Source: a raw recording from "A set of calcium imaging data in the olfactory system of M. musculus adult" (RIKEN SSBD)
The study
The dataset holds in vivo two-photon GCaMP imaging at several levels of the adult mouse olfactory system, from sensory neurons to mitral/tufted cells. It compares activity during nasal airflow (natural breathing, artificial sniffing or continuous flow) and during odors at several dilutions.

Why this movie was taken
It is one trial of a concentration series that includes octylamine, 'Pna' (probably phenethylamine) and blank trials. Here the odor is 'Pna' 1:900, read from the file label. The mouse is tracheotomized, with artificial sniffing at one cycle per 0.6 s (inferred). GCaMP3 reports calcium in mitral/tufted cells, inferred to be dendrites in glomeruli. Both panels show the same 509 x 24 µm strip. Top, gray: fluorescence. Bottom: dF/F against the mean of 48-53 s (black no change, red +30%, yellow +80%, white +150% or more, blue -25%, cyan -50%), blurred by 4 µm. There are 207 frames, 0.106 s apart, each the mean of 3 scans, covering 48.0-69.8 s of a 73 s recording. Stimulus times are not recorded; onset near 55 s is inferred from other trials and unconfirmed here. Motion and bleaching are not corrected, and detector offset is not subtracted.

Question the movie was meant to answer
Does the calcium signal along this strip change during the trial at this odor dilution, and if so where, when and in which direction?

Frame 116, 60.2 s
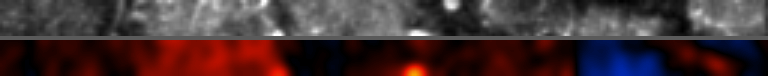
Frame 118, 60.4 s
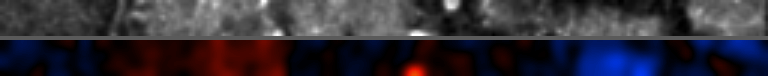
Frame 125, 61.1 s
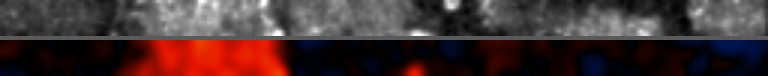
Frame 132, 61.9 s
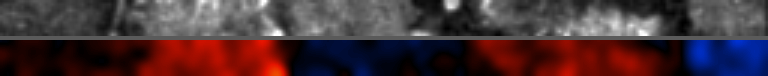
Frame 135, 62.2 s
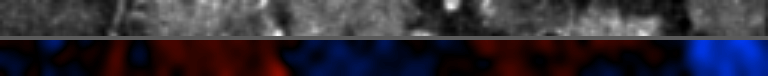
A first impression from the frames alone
Offset-like burst, about three times larger than any response during the odor, starts early in the sniff. Seen: the tufts pulse to 15-20% for eight or more sniffs, then jump from about 10% to 30% in one frame near 61.1 s, peak near 62% at 61.3 s and are back near 6% by 62.2 s. The preceding crests (59.0, 59.6, 60.2, 60.8 s) predict the next at about 61.4 s. The peak therefore lies near an expected sniff crest, but its upstroke starts about 0.3 s after the last crest. The notes treated the burst as off-rhythm; it may instead be one greatly amplified, phase-advanced sniff response. The notes report a similar burst at 1:100 and none in the blank. Offset firing is known in the bulb, but its size, confinement to one glomerulus and position in the sniff are not explained here. Inference: at offset, inhibition ends before the airflow or solvent drive does, so one sniff reaches the tufts unopposed.

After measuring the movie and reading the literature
Odor-end burst resembles response to blank
When the odor stopped, one odor-processing unit in a mouse brain gave a single large burst, in step with the next sniff, in both trials of one odor; it looks much like that unit's first response in the one no-odor blank trial, so the odor may have been masking another stimulus, but this was not tested directly.

What the cause would require cannot be tested here: there are no valve or sniff logs, one blank, one trial per dilution, and no sensory-terminal movie. One prediction that could be tested came out against the favored account.

The burst is real. Of 174 sniff windows in five movies, three show a rise of 30 points or more in this glomerulus: one at odor offset in each of the two Pna trials, and one at the onset of the single blank. In the main movie the signal goes from crests of 14-18% to 60% in one sniff at 61.33 s. Lateral shift is below 0.1 um and a neighboring glomerulus stays flat; depth was not measured. Averaging, blur and excerpting could not create it.

Two parts of the description fail. The burst is not phase-advanced: earlier crests predict 61.37 and 61.55 s in the two Pna trials, and the peaks fall at 61.33 and 61.55 s. Nor is it strictly confined: the dim region to the left also rises by 10-12 points, although that may be scattered light.

The blank changes the context. With no odor, the same glomerulus jumps at about 56.15 s to 39%, a rise of 46 points against 51 and 46 in the Pna bursts. The strip profiles match closely around it (r = 0.97-0.98; 0.92 over the whole strip). In all four odor trials it sits below its blank level at 57-58 s. Odor therefore seems to suppress a response to something else in the stimulus, perhaps solvent, contaminant or flow, and its removal would expose it. This supports the first reader's inference in outline.

The match has limits. The burst peaks are higher than the blank onset, and deconvolved drive is 1.4-1.5 times larger. The blank had adapted to 17% by that time. Most important, the sniff after the burst carries no clear extra drive (-12 to +6), whereas the blank is still driven (+9 to +16). If a shared drive simply outlasted the odor to 62.3 s, that sniff should have been driven too. Octylamine also fits poorly: it suppresses more but releases 22 points at 1:300 and nothing beyond the baseline range at 1:100.

I put unmasking at about even odds. A bulbar OFF response or rebound, alone or added, comes next, then a concentration optimum during clearance. Offset responses within a sniff are known in mitral/tufted cells (PMC6397952), as are OFF responses in the glomerular layer and odor antagonism. What is left as new is the resemblance between one glomerulus's offset burst and its own blank-onset response. The probable source paper was not available.

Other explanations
1. Bulbar OFF response or postinhibitory rebound, alone or added to unmasking, about 27%. For: one-sniff duration and size above the blank; G5 also overshoots after odor. Against: G2 is above baseline during Pna, and octylamine, which suppresses it below baseline, gives less. The blank already evokes a similar map and rise.
2. Falling concentration passing through an optimum for G2, about 12%. For: one-sniff duration; the blank line could carry a trace of odor that excites G2. Against: no such burst while concentration rises, and onset on the first or second sniff despite a 9-fold dilution difference. Not excluded.
3. Flow or pressure step at valve closure, about 6%. For: all odor trials show some rise near 61.2-61.5 s. Against: the 1 blank has no step there (14-16 points per sniff). If the blank used a different valve path, this stands.
4. Motion, focus, saturation or display, about 3%. Against: shift <0.1 um, G3 flat, recurrence at 1:100. Depth not measured.
5. One larger artificial sniff, about 2%. Against: G3 flat and G6 falling.

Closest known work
NEAREST: PMC6397952 (opened, passages): some mouse mitral/tufted cells signal sniff-to-sniff concentration decrements, like OFF cells. Same: bulb output signal within one sniff after a decrease. Differs: awake-mouse spikes, read as concentration-change coding; no matching blank response in the passages read.
PMC3578271 (opened, passages): OFF responses in juxtaglomerular neurons that track odor offset. Same: calcium rise at offset. Differs: other cell types; no blank comparison in the passages read.
PMC7335155 (opened, passages): widespread antagonism in sensory neurons for mixtures. Same: a possible way for odor to suppress a second stimulus. Differs: inputs, defined mixtures; no offset burst in the passages read.
PMC3610170 (opened, passages): M/T glomeruli; extra sniffing at offset can give apparent offset responses. Differs: sniffing here is artificial.
PMC13116878 (opened): basal glomerular activity, partly airflow-driven per its abstract; no offset match found.
LEFT AS NEW: the resemblance of an offset burst in M/T tufts (2 trials, one glomerulus) to the same glomerulus's blank-onset response, in strip profile and raw rise.

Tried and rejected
Phase advance: rejected in 2 of 2 Pna trials. Strict single-glomerulus confinement: weakened. Equality of burst and blank onset: holds for raw rise only; fails for peak, deconvolved drive and duration, so the earlier claim that blank size largely accounts for the burst is withdrawn. Octylamine 1:100 offset rise: withdrawn as evidence, within its baseline range. Automated onset detection for G2 not used, because it triggers on small negative deviations; the blank onset was read from the trace. A first registration script failed and was replaced. Gray-panel dF/F is about twice the dF/F panel because of display contrast, so the dF/F panel is used for sizes. Deconvolution assumes a linear, single-exponential indicator.

